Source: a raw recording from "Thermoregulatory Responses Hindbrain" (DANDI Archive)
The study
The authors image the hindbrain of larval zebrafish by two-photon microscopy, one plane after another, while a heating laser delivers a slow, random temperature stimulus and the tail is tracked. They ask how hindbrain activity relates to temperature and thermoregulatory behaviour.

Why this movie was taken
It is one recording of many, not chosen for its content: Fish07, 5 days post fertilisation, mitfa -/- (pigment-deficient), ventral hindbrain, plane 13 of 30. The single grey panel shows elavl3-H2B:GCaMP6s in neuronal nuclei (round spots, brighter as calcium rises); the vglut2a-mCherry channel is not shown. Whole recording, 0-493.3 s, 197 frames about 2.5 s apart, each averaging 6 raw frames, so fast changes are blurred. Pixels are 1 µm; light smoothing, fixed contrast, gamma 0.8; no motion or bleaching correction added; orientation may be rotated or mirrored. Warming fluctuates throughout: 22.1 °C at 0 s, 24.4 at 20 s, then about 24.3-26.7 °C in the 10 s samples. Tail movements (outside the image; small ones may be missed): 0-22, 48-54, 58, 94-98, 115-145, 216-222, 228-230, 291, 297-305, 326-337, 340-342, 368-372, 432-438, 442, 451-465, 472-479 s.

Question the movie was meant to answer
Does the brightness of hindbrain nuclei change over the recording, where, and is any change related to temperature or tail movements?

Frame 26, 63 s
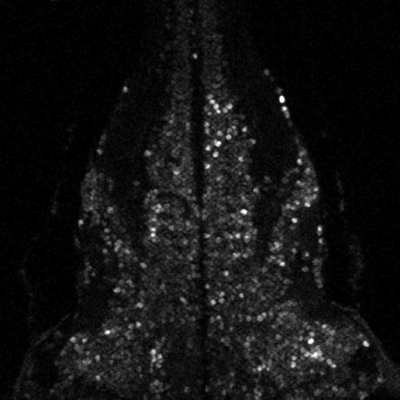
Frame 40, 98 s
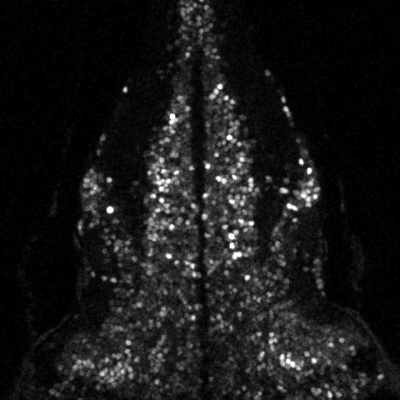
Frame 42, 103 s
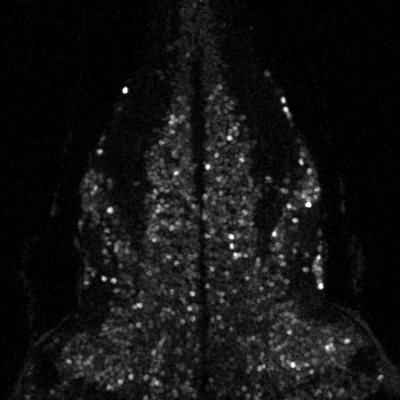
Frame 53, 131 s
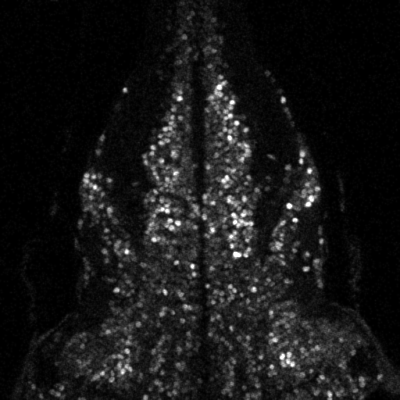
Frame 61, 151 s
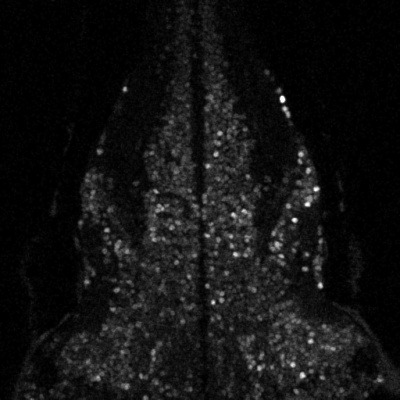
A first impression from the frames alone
A one-sided caudal cluster lights up around the brief movements that fail to switch on the broad active state. The three movements that did not restore the broad state (58, 291 and 442 s) each have this cluster active nearby. It is sharp at 60-63 s and still visible at 70 s, brightens from 287 s to a peak at 292 s and is still visible at 294 s, and is bright at 451 s while both columns are low. It also appears at 408 s and weakly at 252 and 352 s, where no movement was detected, although small ones may be missed. The notes treat these as separate events. Inference: these may be lateralised premotor neurons for weak or one-sided tail deflections, with the broad state reserved for stronger swimming. The rise from 287 s, before the 291 s movement, could be preparatory. Caveats: 451 s is also the first moment of the next bout, and a tilted plane could expose the group on one side only.

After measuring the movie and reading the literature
Caudal hindbrain cells join a left-right alternating network
In 2 of 5 fish examined, a few cells near the spinal end of the hindbrain brighten together with cells further forward on the same side, alternating with the other side; they are not specially tied to brief tail movements and resemble a known turning and gaze circuit.

What cannot be tested comes first: the material has no tail direction, eye position, axial motion or atlas location. Cause and cell identity are therefore inference.

The first reader saw a one-sided group of nuclei near the spinal end of the hindbrain and linked it to brief movements that failed to switch on the broad active state. The group is real: two right medial nuclei follow each other (r=0.92) and rise about fivefold in displayed brightness. The brightest nucleus in the row is independent of them. In-plane shift explains 2.8 % of the variance, and 16 of 18 neighbours do not share the events.

The proposed movement link is not supported. Nine of 20 peaks fall within 5 s of a movement, as expected by chance; one of three brief movements aligns. The onset average before movements is at the null (P=0.32). Some results lean the other way: activity near the three brief movements is somewhat high (P=0.06), and the pair rises strongly before 5 of 15 onsets. Those might be turns to one side, which cannot be checked.

The group has a counterpart. A left caudal nucleus opposes it (r=-0.50) and is below its median at 16 of 20 pair peaks. Cells following the pair lie on its side (15 against 0) and cells opposing it lie across the midline (5 against 0). Cells picked in one half of the recording mostly keep their sign in the other, less cleanly: 32 of 46 followers and 16 of 27 opponents (two splits pooled). Without chosen seeds, the caudal left-right difference follows the rostral one (r=0.69, null maximum 0.32) in 36 of 36 windows and in quiet frames (0.55, null maximum 0.37).

One of four other fish repeats it strongly (r=0.69; quiet frames 0.77). Two show nothing and one shows the opposite sign. The claim therefore covers 2 of 5 movies, with unmatched depths.

The best match is the turning region or hindbrain oscillator with same-side caudal partners. Dunn and colleagues report turn-side tuning in that region and in the inferior olive, with a same-side projection. Wolf and colleagues report a self-sustained oscillation with a few caudal members. The plane is labelled ventral and the turning region is described as dorsal, so these cells may be partners rather than the region itself. A separate gaze network is not excluded.

The depositing paper (PMC10310322) maps swim-direction neurons but, in the passages read, does not describe this alternation. The phenomenon is known. The practical lesson is that one-sided activity should be checked against alternation before it is assigned to nearby movements.

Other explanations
1. Premotor cells for weak or one-sided movements (first reader). For: rise from 287 s before the 291 s movement; rises before 5 of 15 onsets; P=0.06 near the three brief ones. Against: 9 of 20 peaks near movements is chance; 1 of 3 brief movements aligns; onset average at null. Undetected small deflections and direction are untested. As cells specific to weak movements about 5 %; a turn-side bias in general is not excluded and would fit ARTR.
2. Gaze, saccade or eye-position network (integrator, pre-saccadic cells) apart from ARTR/HBO. For: opposed sides, ramps, known caudal sites. No eye data. About 25 %.
3. Depth shift or tilt. Against: 2.8 % of variance from in-plane shifts, 16 of 18 neighbours unaffected, opposing cells across the midline. Axial motion not measured. About 3 %.
4. Temperature. Against: r=0.15, derivative 0.14, coarse samples; the pattern opposes sides. About 2 %.
5. Antiphase made by global regression. Against: side bias and caudal-rostral link survive without it. About 1 %.

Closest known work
Nearest, opened in passages: PMC4841782 (Dunn 2016): turn-side tuning in ARTR (rhombomeres 2-3), rhombomeres 4-6 and inferior olive, mostly same-side; medial ARTR projects to the same-side inferior olive. Same: rostral medial and caudal same-side groups, sides alternating. Differs: they decoded turn direction; here there is none, and warming fluctuates.
PMC5608914 (Wolf 2017, opened): self-oscillating rhombomere 1-3 population with a few participants in rhombomeres 4-7, also in eye-fixed fish. Same: alternation with caudal members. Differs: gaze measured.
PMC10171858 (opened): ARTR persistence depends on water temperature, 18-33 °C; not tested here.
PMC8260785 (opened): pre-saccadic ramp cells, about 10 % in rhombomeres 7-8; no eye data here.
PMC10883660 (opened): inferior olive visual responses, not spontaneous alternation.
PMC3752323 (search abstract only): ventromedial spinal projection neurons in turns.
LEFT AS NEW: only the same pattern in 2 of 5 nuclear-GCaMP movies under fluctuating warming; no new mechanism.

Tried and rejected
Movement-locking of pair: none beyond circular shifts; onset-triggered average: none significant. Linear temperature correlation: weak. Image shift: 2.8 % of variance. Three-cell row as one unit: brightest nucleus independent. Zero-crossing dwell as evidence for a 20 s period: rejected, movies without the link give 8.5-10.8 s too. Best-seed maps in other movies are selected after the fact, so repeats are counted with the seed-free test. 502 had 7 own-side significant cells but no caudal-rostral link. Not available: tail sign, eyes, axial motion, neighbouring planes, atlas registration.
PROCESSING: averaging six raw frames (2.5 s) and slow nuclear GCaMP hide order within one frame, so zero lag is not simultaneity. Smoothing (0.6 px, plus 1.2 px in analysis) could share light between the adjacent pair, inflating their r=0.92, but not link cells about 200 px apart or on opposite sides. Fixed contrast and gamma 0.8 distort amplitudes. A single plane can hide counterparts. No excerpting: the whole recording was used, though the alternation test drops the first 8 frames.

